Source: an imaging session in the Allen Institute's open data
# One motor cortex neuron, several ways to fire it

In this mouse, one excitatory neuron in the motor cortex controlled a water spout. A single burst from the cell was usually enough to bring the spout to the tongue. The neuron produced such bursts before the task began, during trials, and just after the mouse had finished drinking, and their typical size was similar in all three settings. Its company differed. One neighbour joined it during trials, another joined it after drinking, and both mostly stayed out of its bursts at rest.

For about three quarters of the session, the neuron started bursts about as often in trials as it had at rest. When trials sped up near the end, after a slump, the bursts became more frequent without becoming larger. Underneath all this, the whole patch of cortex pulsed about once every second and a half, and the pulsing faded around each reward.

## The circuit and the task

Excitatory neurons in layer 2/3 of motor cortex combine input from sensory cortex, thalamus and each other, and pass the result to the deeper layers that command movement. A brain–computer interface gives one of them, the conditioned neuron, a direct effect on the world. Earlier work with this task found that mice raise that neuron's activity within tens of trials, while most of its neighbours change little (Daie et al., 2026, preprint).

Here 21 hand-picked cells were imaged 125 µm deep in the primary motor cortex of a six-month-old female mouse. "Neighbours" are the other 20, at unknown distances. The cells expressed the slow calcium indicator GCaMP6s, so a "burst" below means a large calcium transient, probably several spikes. Signal sizes are percentage changes from baseline fluorescence.

After four minutes of rest came 116 trials over about 25 minutes, with one two-minute break. Each trial began, once the conditioned neuron was quiet, with the spout withdrawn and a tone. Whenever the neuron's fluorescence exceeded a threshold, the spout stepped closer, faster for brighter signals. It had to travel 6 mm within ten seconds, after which a lick released water. The mouse succeeded on 93 trials (80%), taking a median of 3.0 s, and then licked for about 1.3 s. The records do not give its earlier training.

Each cell's fluorescence has two parts. A **shared signal** appears in every cell at once and probably comes largely from neuropil, the surrounding mesh of axons and dendrites. The remainder is the cell's **own signal**. Bursts and single-cell responses below refer to that remainder, and burst rates count only time when the cell was not already active.

## The resting cortex pulses

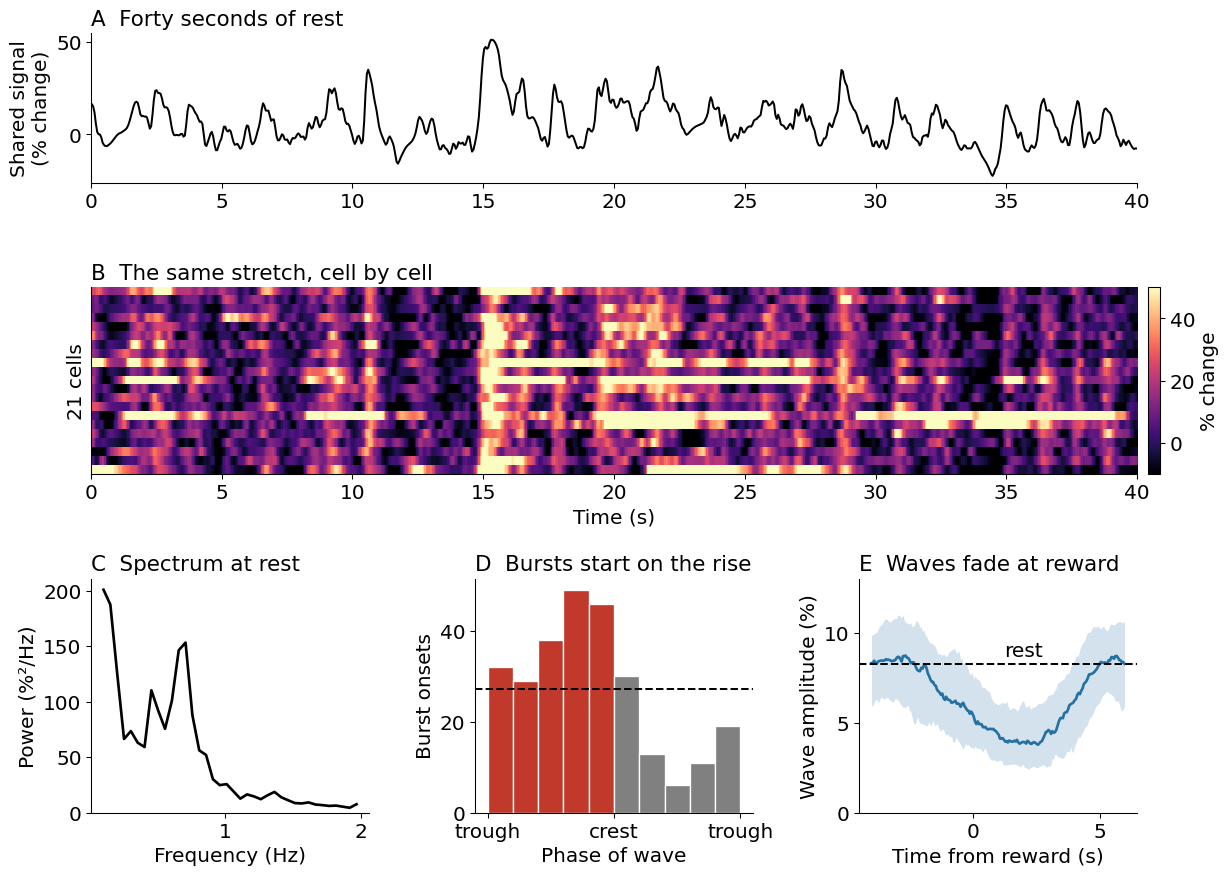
At rest the shared signal rose and fell in waves, with a spectral peak near 0.7 Hz. (The traces above bridge a 0.8 s imaging pause every 11 s, which does not create the peak.) A typical wave was 19% high and 0.6 s wide, and the median gap between crests was 1.6 s. All 21 cells carried the rhythm, nearly in phase. At these frequencies, two separate groups of ten cells agreed with a correlation of 0.85.

Cell bodies tended to fire as a wave rose. Of 273 bursts at rest, 71% began in the rising half of the cycle, against 50% when burst times were shifted at random (p < 0.001). The bias was as strong for bursts at least four times the height of a typical wave, so leakage of the wave into the cell's signal is an unlikely explanation. The conditioned neuron itself was at most weakly tied to the rhythm.

The rhythm persisted in the task. Its amplitude, which is half the swing from trough to crest, was 8.3% at rest and 8.4% just before the tone. Around reward the waves gave way to a single broad rise of about 33%. Their amplitude fell to 4.0% between 1 and 2.5 s after reward, dropping on 76 of 91 rewarded trials, and had recovered by 5 s. In the middle of failed trials it stood at 7.9%. It would be natural to blame misses on an idling cortex, but larger waves before the tone did not predict slower trials.

The waves probably reflect synchronous synaptic activity in the local network. In quiet waking, rodent sensory cortex is known to show large slow fluctuations, which thalamic and cholinergic input suppress during movement (Poulet and Crochet, 2019). Tissue movement is a less likely source, since the waves rose faster than they fell, as calcium signals do, and were unrelated to coarsely sampled brain displacement (correlations of 0.07 or less).

One rival remains. Some mouse lines with this kind of transgene show recurring epileptiform events at about 0.1–0.5 Hz (Steinmetz et al., 2017). Without an electrical recording, a rhythm this regular cannot be certified as normal.

## Trial start stirs the neighbours but only loosely times the burst

The start of a trial lifted the shared signal by 11%, with half of the rise complete in 0.3 s. Seven of the 20 neighbours added a significant rise of their own. These values come from 80 trials with no success in the first 2.5 s, so reward does not contaminate them. The strongest cue cell rose by 63% on average, but fired strongly on only about half of trials.

Much of this may be the mouse moving in response to the tone or the withdrawing spout. From trial to trial, both the shared rise and the cue cell's response closely followed a small shift of the brain in depth (rank correlations 0.74 and 0.77).

The conditioned neuron had no sharp timing. It started about 11 bursts per minute in the first 1.5 s after the tone, as many over the next two seconds, and 6–9 thereafter, depending on how a burst is defined. Between trials the rate was about 7. Trial start still mattered a little. Replayed through an approximation of the spout's rule, its activity succeeded within 4 s on 52% of starts from the tone, against 39% from other quiet moments in the task (p = 0.006). Once a burst came, it was decisive: 88% of bursts within trials brought the spout home inside two seconds, typically in 0.9 s.

Misses were not, on the whole, trials that the circuit ignored. The shared signal rose by 14% at the start of misses and by 10% at the start of slow successes, an insignificant difference. The cue cell fired a very large burst within 2.5 s of the tone on 12 of the 23 misses, the same proportion as on slow successes.

The neighbourhood could therefore respond without recruiting this particular cell. Experimenters in this task deliberately choose active neurons with weak responses to trial start (Daie et al., 2026), so the gap may be there by design.

## Similar bursts come with different partners

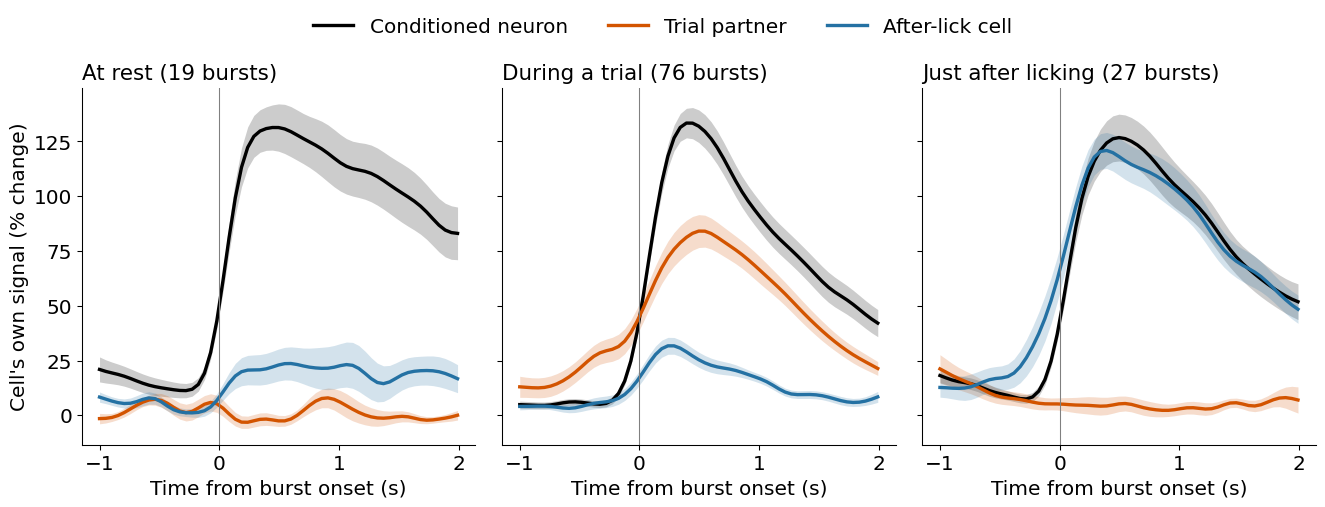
The conditioned neuron's bursts ranged from about 60% to 300%, but had similar median peaks of 151% at rest, 128% during trials and 131% in the three seconds after licking ended. Those at rest lasted longer. Its two most context-dependent neighbours told these occasions apart.

One, the **trial partner**, joined 44 of 76 bursts during trials, meaning that its signal rose by more than 30 percentage points. It joined only 2 of 27 after licking and 1 of 19 at rest, when it hardly fired at all. The other, the **after-lick cell**, joined 26 of the 27 bursts after licking, 25 of 76 during trials and 3 of 19 at rest. For each cell, the difference between trial bursts and after-lick bursts was far beyond chance (p < 0.0001), even allowing for having picked the two out of twenty.

The cells were not merely active in the same part of the trial. At matching moments of other trials, the trial partner rose only 19% of the time and the after-lick cell 39%.

Trial bursts were also widely shared. Nine of the 20 neighbours rose significantly with them, and the shared signal rose by 14%. Bursts after licking came while the shared signal was falling, as it did then with or without a burst.

The trial partner was not simply reporting the moving spout. It joined 10 of the 26 other bursts between trials, when the neuron could not advance the spout. Although its average trace rises early, neither cell consistently led from burst to burst (median difference under 0.1 s). Optical spillover does not fit either: bursts of equal size would spill equally into a neighbour in every context.

The likely explanation is that the conditioned neuron belongs to more than one group of co-active cells and can be recruited by different inputs. One guess is that the trial group accompanies a movement that the mouse uses to bring the spout, and the after-lick group accompanies a different movement. These data show neither body movement nor synaptic connections. Whatever the cause, the interface saw similar output from quite different states of the circuit.

## Improvement came late, through more bursts

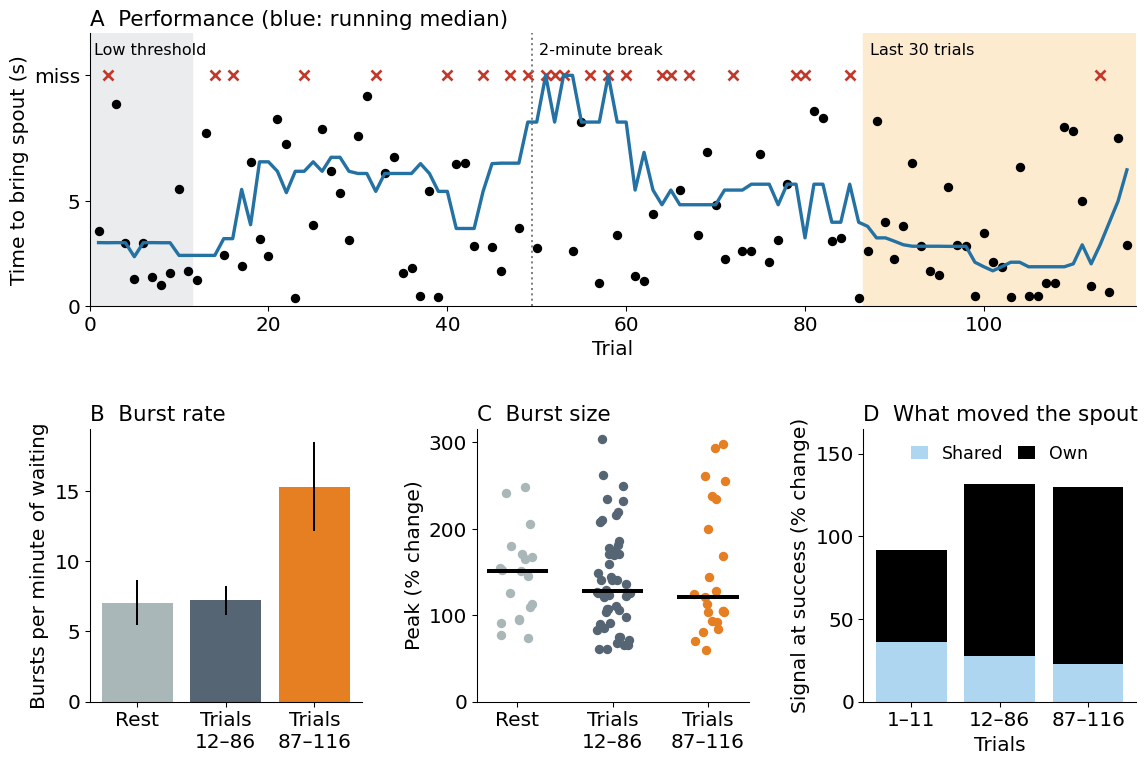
The neuron was capable from the outset. It spent 30% of the rest period above the threshold used for most of the task, compared with 25% of the task itself. Replayed from a quiet start, its resting activity would have succeeded in 48% of ten-second windows.

The threshold was raised after about eleven trials. Over trials 12–86 the mouse succeeded 72% of the time, and the median trial took 6.3 s when misses are counted as slowest. In the last 30 trials it succeeded 29 times and the median fell to 2.9 s. This boundary was chosen after seeing the data, but a late speeding survives a shuffle test that allows for choosing the boundary (p = 0.004). Much of the gain in successes was recovery from a slump around the break, when the mouse missed 12 of 24 trials. Before the slump it had already succeeded on 27 of 32, though slowly (median 6.4 s).

While waiting for the spout, the conditioned neuron started 7.2 bursts per minute in trials 12–86, close to its resting rate of 7.0. In the last 30 trials it started 15.3 per minute (p = 0.04, allowing for the choice of boundary), about twice its rate even before the slump. Median burst size barely moved, from 128% to 121%. Its baseline brightness also drifted up by about 10%, which brought it nearer the threshold. Removing that drift cost only one or two replayed successes in those final trials, but left their speed advantage marginal (p = 0.05).

The change was only partly specific to the task or to the cell. Bursts between trials also tended to increase, from 5.9 to 10.4 per minute (p = 0.07). Across all task time the neuron's event rate rose 1.4-fold while the median neighbour's barely changed, yet four neighbours increased more than it did.

The circuit probably became more likely to enter a state that it could already produce. Learning could do that by strengthening inputs to the neuron, and the earlier work found changes in local connectivity after this task. The mouse might equally have begun repeating a useful movement, or become more alert. This session cannot separate those possibilities.

## The surrounding tissue earned some of the water

The interface read all the light from the conditioned neuron's position, including the shared signal. At first the threshold sat only about 36% above baseline, a height that the shared signal could reach alone. On three of the first ten successes, the neuron's own signal never reached 50% at any point on the way to reward. On those trials the shared signal peaked at 38–73%. After the threshold rose to about 57% above baseline, none of the 83 successes was of this kind.

At the moment of success, the shared part made up 39% of the signal in the first eleven trials, 21% in the middle of the session and 18% at the end. It still mattered after the threshold was raised. Removing it cut replayed successes in trials 12–86 from 53 to 41 of 75, but only from 28 to 26 in the last 30.

Early on, then, broad activation of the cortex could earn water with little help from the chosen cell. This looks like a shift from general to specific control, but much of it follows from the experimenter's stricter threshold. At the fixed threshold, the shared signal at success declined only modestly over trials (rank correlation −0.25, p = 0.02).

## One cell follows drinking, and two were busiest at rest

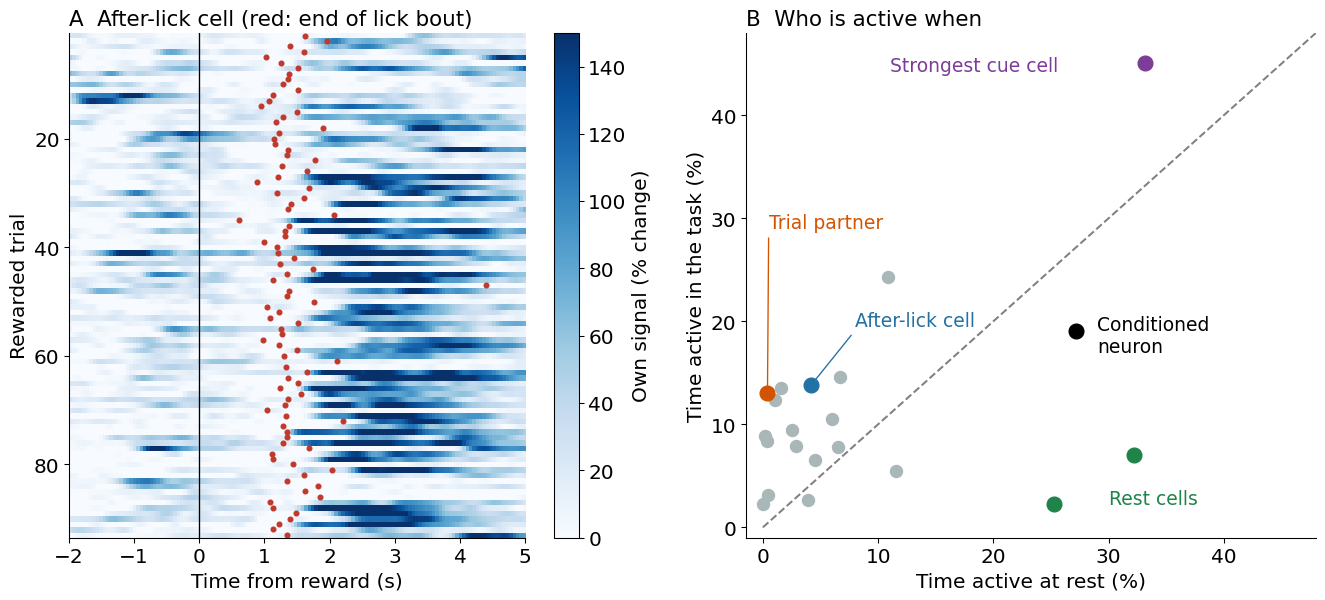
The after-lick cell was nearly silent while the mouse drank, and then fired on 69 of the 93 rewarded trials. Its response began a median of 0.56 s after the last lick of the bout, and rarely preceded that lick. Longer bouts went with later responses (rank correlation 0.35, p = 0.003). At the matching time after misses, which brought neither water nor lick bouts, its signal averaged just 4%. When it responded strongly, the conditioned neuron tended to do so as well (rank correlation 0.58).

Its average response grew from 32% over the first 26 rewards to 70% thereafter, while lick bouts stayed the same length. That growth is tentative (p = 0.025, in a cell singled out from 21). The cell might signal swallowing, jaw closure or a return to resting posture. Motor cortex activity tied to the end of drinking has been seen before in this task (Daie et al., 2026).

Sixteen of the 21 cells spent more time active, meaning above 50%, in the task than at rest. The trial partner went from 0.4% of the time to 13%. Two cells did the opposite most clearly, falling from 25% and 32% of the time at rest to 2% and 7% in the task. At rest these two fired in a few long episodes, mostly when the conditioned neuron was quiet, and so closely together (correlation 0.84) that they could be parts of one neuron. In the task their correlation dropped to 0.32.

The switch outlasted the trials. In the 70 s imaged during the break, these two stayed fairly quiet and the trial partner was still active 13% of the time. A lasting change of posture or state after the single rest period could explain both.

## What rest and task have in common

Cells that fluctuated together at rest tended to do so in the task. The two patterns of pairwise correlation matched at 0.52, or 0.43 with two possibly duplicated cells left out, where shuffling cell identities rarely exceeded 0.14. Equally short stretches of the task matched the remainder of the task better, at 0.59–0.77. The task thus appears to reuse existing groupings while changing which of them are active.

Information about the trial was spread across the neighbours. On held-out trials, their own signals distinguished four moments (before the tone, spout approach, licking and after licking) with an average accuracy of 33% from one cell, 48% from five, 56% from ten and 65% from all twenty. Chance was 25%, and the shared signal alone gave 43%.

Brain displacement alone gave 52%, which is a warning that these moments also differ in how the body moves. The tissue shifted by about 3 µm in depth around reward. Displacement could account for 38% of the slow variation in the shared signal during the task and 44% in the strongest cue cell, which may really be a movement cell. It accounted for only 5% in the conditioned neuron's own signal, 11% in the trial partner's and 2% in the after-lick cell's, so the findings on those three are on firmer ground.

The protocol also sent a trigger meant for light stimulation, lasting about 2 s, starting 2.2 s after each reward and at the end of each miss. The records do not say whether light was delivered. About half of the conditioned neuron's after-lick bursts began while it was on. The after-lick cell usually began firing before the trigger (45 of 69 responses) and ignored it after misses. The waves also began fading well before it, although they dipped after it on misses too, so an added effect cannot be excluded.

These are 21 selected cells in one mouse on one day. Within that limit, they show a neuron that already had the burst the task required, produced it alongside different neighbours at different moments, and near the end produced it more often.

